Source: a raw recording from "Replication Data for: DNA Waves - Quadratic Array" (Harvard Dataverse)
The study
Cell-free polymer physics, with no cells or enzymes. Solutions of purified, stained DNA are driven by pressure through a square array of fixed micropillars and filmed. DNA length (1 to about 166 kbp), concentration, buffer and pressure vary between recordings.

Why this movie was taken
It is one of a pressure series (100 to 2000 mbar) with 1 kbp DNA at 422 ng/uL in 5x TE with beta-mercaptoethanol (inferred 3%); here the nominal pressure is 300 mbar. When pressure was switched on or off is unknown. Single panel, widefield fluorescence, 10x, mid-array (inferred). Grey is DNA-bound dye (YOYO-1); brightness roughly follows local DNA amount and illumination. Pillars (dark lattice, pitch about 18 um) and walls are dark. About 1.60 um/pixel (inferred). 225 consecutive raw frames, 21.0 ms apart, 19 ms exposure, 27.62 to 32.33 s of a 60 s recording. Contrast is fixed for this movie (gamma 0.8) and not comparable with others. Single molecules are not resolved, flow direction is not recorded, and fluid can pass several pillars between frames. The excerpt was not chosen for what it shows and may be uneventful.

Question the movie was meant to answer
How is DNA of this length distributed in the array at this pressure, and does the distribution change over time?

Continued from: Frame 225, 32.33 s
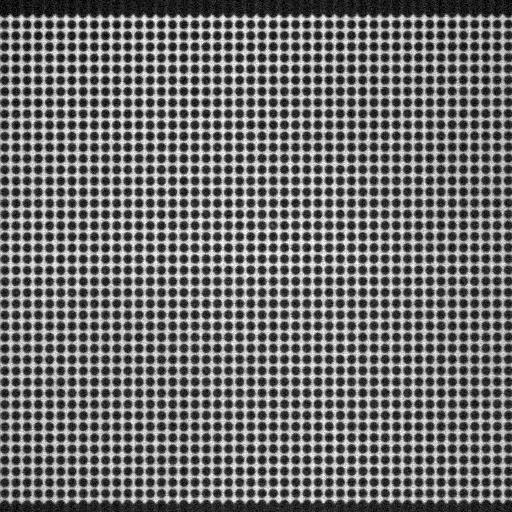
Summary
Short, stained DNA fills the liquid between fixed pillars, under a pressure meant to drive it through them. A 1 kbp chain is about 0.34 µm long and probably coils to a radius of gyration near 0.06 µm. Scaling from a published value for 10 kbp [PMC9611613], 422 ng/µL is about half the overlap concentration. Flow between pillars would stretch the chains, but they probably recoil within about a millisecond, too fast to carry much elastic stress from one pillar to the next. In other work, long DNA at high concentration forms waves in square arrays, while DNA shorter than the row-to-row distance is reported not to [PMC10893274].

Here the DNA stayed nearly evenly spread from 27.62 to 32.33 s. YOYO-1 signal filled the gaps up to both side walls, and no travelling band, front or wake appeared; differences between frames were grain-level flicker. A faint fixed streak, about 4% brighter than its flanks and some 90 µm wide, ran along the channel near its middle throughout. Overall signal did not fade. One pillar near mid-array stayed slightly less dark, without growth or a trail. The images do not show whether the liquid moved, so passive transport by flow remains an inference.

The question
The movie answers this partly. The DNA is uniform to within a few percent, apart from faint lengthwise structure across the channel, and does not change over 4.7 s. The streak's contrast was 3.9% in the first second and 3.8% in the last, in the same pillar rows. A travelling wave about 260 µm long would have been detected at an amplitude of 0.2%, and none was. The same measurement does find slow changes in lengthwise bands at 500 mbar and, more clearly, at 2000 mbar. The uncertain part is what the steadiness means at 300 mbar, because flow is not visible and the time of pressure onset is unknown. Waves only a few pillars long could be smeared during the 19 ms exposure, sub-gap patterns could be missed, and a broad cross-channel gradient cannot be fully separated from shading.

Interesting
1. The lengthwise streak differs between recordings of the same field: weaker at 100, 200 and 500 mbar, and replaced by other bands at 2000 mbar. Illumination alone is therefore unlikely, and I am fairly sure that part of it is uneven DNA or dye. It may be slightly uneven solution drawn out along the flow from upstream, since diffusion would need minutes to erase it; gathering in the array is possible but less likely. Imaging the inlet, or a small free dye at the same pressures, would test this.

2. One pillar near mid-array carries a small, elongated patch of extra signal. The same pillar shows it at similar strength at every pressure from 100 to 2000 mbar, so I am confident that it is a lasting fixed feature, but not of its cause: a pillar defect, debris or a little firmly adsorbed DNA. Rinsing with dye-free buffer and brightfield imaging would separate these.

3. Signal falls off by about a tenth toward one end of the field. The fall-off is nearly identical at all five pressures, so uneven illumination is the clear explanation.

4. Narrow gaps between two pillars look about a quarter dimmer than pockets between four. The ratio is almost unchanged from 100 to 500 mbar, so optical blur probably explains it; confidence in any DNA effect is low. Higher magnification, with small dye and with DNA, would test it.

